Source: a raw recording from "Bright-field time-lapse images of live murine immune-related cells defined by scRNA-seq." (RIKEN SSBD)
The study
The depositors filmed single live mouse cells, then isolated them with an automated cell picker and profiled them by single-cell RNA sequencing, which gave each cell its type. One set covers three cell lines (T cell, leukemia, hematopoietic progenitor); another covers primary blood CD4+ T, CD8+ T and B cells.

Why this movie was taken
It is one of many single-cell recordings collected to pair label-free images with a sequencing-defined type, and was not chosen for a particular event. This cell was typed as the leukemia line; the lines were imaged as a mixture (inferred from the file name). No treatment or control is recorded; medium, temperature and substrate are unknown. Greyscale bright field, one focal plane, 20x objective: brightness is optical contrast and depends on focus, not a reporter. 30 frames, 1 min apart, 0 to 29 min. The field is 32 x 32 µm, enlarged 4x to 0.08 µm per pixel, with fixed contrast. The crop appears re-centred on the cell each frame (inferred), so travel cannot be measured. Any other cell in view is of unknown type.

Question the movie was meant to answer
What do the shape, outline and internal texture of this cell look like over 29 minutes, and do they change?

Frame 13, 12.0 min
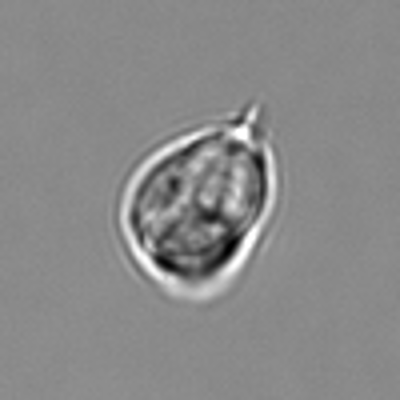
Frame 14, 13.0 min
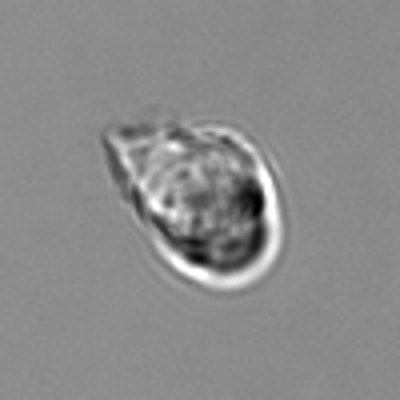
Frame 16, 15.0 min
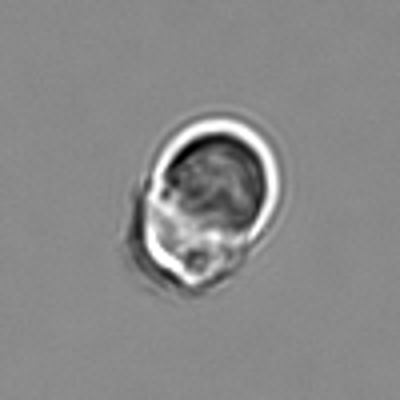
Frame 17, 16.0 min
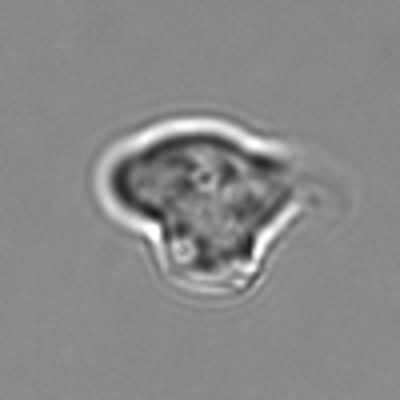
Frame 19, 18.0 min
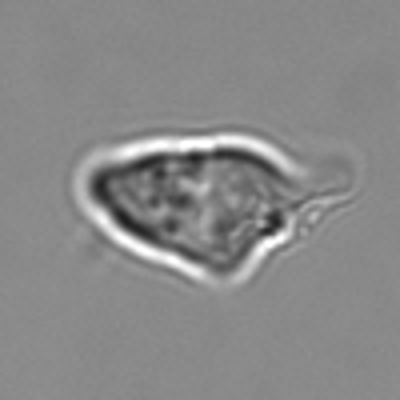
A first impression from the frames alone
A thin-rimmed sector in the compact cell may foretell where the next protrusion opens. Seen: the contracted cell is not optically symmetric. One side has a broad bright halo and dark inner edge, while another has a thin, doubled or tufted rim. The next extension usually arises in or beside the thin-rimmed sector: near the upper rim after frame 13, the ragged fringe side after frame 21, the tuft side after frame 25. Frame 23 to 24 fits only loosely, and after frame 16 the winning fan lies off the cap. Inference: retraction may not erase polarity, and weakly supported or folded cortex may remain as a memory of the front.

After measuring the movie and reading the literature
Thin cell edge does not foretell next protrusion
One side of this crawling mouse leukemia cell often has a thinner optical rim; the next extension fell near that side in 16 of 29 one-minute steps, but the rim matched the previous extension just as well, said nothing about travel, and the match was absent in four of five other cells.

First what is missing: the decisive test, a focal stack separating thickness from tilt, cannot be run, and nothing here reports on the cortex. The tests that could be run were a full count, a forward-against-backward comparison, direction of travel, and repetition in five other movies.

The first reader saw that this leukemia cell, when drawn together, has a broad bright rim on one side and a thin or tufted rim on another, and proposed that the thin side marks the next protrusion, as a memory of the old front.

The asymmetry is seen. In the five named frames halo width runs from about 1.1-1.3 µm on one side to 0-0.6 µm on the other, robust to centring. It occurs in extended frames too, and fades over two to three minutes.

The link to the next tip is weak but above chance in this cell: within 60° in 16 of 29 steps and in 9 of 15 compact frames. Among the five named frames only two or three fit, depending on the measure; frame 16 misses by 113° and frame 23 by 158°. A sign that foretells should match the tip after better than the tip before. Here the cosines before, during and after are 0.30, 0.33 and 0.24, and in compact frames 0.46, 0.28 and 0.31. The interval on the difference is wide, so a small forward effect remains possible, but none is shown. The rim looks at least as much backward as forward.

The record says travel cannot be read. The faint background texture lets it be recovered: shifts close in 96% of triples, and in another movie they match a tracked debris particle in 7 of 7 steps. The thin side lies within 60° of the next travel in 9 of 27 steps, exactly chance. Two other leukemia cells do show a link by one of two measures (16/28, 12/21), so the test can find one.

For the next tip the claim repeats in none of three other leukemia cells and in one of five movies overall, the nearly round progenitor, by one measure only. Its thin side is nearly fixed over the movie, as a tilt would give, though the preferred direction differs between movies.

The likeliest account, an inference, is ordinary: the halo is thin where the cell is flat, folded or still withdrawing a lamella, and broad where it is tall; halo and inner dark edge rise and fall together. Against a pure 'already there' account, 6 of 11 tips still came near the thin side when the current tip was elsewhere.

Memory of pseudopod position and polarity is described in amoebae and neutrophils. What would be new, the rim as a forward marker, is not supported.

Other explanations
1. Ordinary short persistence of a front/rear axis, thin side as current or recent front: likelihood 0.5 as a contributor in main, other2, other4. For: 2-3 min decay; thin side along travel in other2 and other4. Against: in main travel has no 1-min persistence (-0.05).
2. Retraction memory in weakened or folded cortex (first reader): 0.08. For: main compact frames, thin side marks the previous tip (0.46) and weakly the next (0.31). Against: no forward excess, misses at f16 and f23, no repeat in three leukemia cells; in other2 compact frames the sign goes from 0.33 before to -0.20 after (1 of 10 hits).
3. Fixed tilt or oblique illumination: 0.15 as a contributor. For: thin side nearly fixed in other5 (R 0.79) and other6 (R 0.84). Against: direction differs between movies (254, 105, 21, 28, 92, 45°) and turns in main (R 0.43).
4. Selection of a few good pairs by eye: 0.5 as a contributor. For: the five named pairs are not better than random (p 0.26). Against: the full count in main is above chance before correction for many tests.

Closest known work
Nearest: PMC7877599 (opened in passages): Dictyostelium, neutrophils, mesenchymal stem cells and a chytrid keep a memory of pseudopod position (~20 s in Dictyostelium) and of polarity axis (~2 min). Same: the next protrusion is biased by the recent front. Differs: pseudopod positions and reporters, not rim optics. What would be left as new is only the optical rim as a forward marker, which is not supported here.
PMC3310873 (opened in passages): excitable-cortex-and-memory model; same idea as the first reader's inference.
PMC2668753 (opened in passages): split pseudopods at ~55-60° to the previous one, de novo ones nearly random; 1-min sampling misses most of this.
PMC5532237 (opened in passages): cell geometry predicts bleb sites in rounded Dictyostelium; different predictor (curvature).
PMC10150694 (opened in passages): in HL60 cells at a fork, structural asymmetries do not predict the winning front until late; agrees with the negative.
PMC11520405 (abstract only): migrating immune cells drift out of focus in label-free movies.

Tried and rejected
Measurements against my reading, all kept: newly covered area in main +0.23 (p 0.04) aligned by body core and +0.43 (p 0.001) by the depositors' crop, compact +0.33 (p 0.033) by crop but +0.12 (p 0.27) by core; crop re-centring mixes shape with position. Lab-frame new area in main +0.17 (rotation p 0.09; circular shift at its floor, p 0.04). Pooled over six movies, crop-aligned +0.10 and +0.13 (p 0.01, 0.008), lab-frame -0.02 (p 0.028 against a more negative null); without main p 0.29, 0.11, 0.15. other5 crop-aligned +0.29 (p 0.04).
Registration: first version gave implausible peaks; with restricted search and closure test 96% of main triples close within 2 px, chance 4%, but only 54-79% in other3-other6, where unreliable steps were dropped. With debris masked out, shifts in other2 match an independently tracked debris particle within about 1.5 px in 7 of 7 steps. Whether the texture lies on dish or sensor is unknown, and steady displacement in other5 may be drift, not crawling.
Circular-shift p cannot go below 0.04. Many tests, no correction. Not possible: focal stack, cortex reporter.
Raw data: 4x bicubic enlargement and fixed contrast cannot create a 1 µm rim difference that turns with the cell; no averaging or projection. Focus or tilt in the single plane can affect it, and re-centring can affect crop-aligned measures.

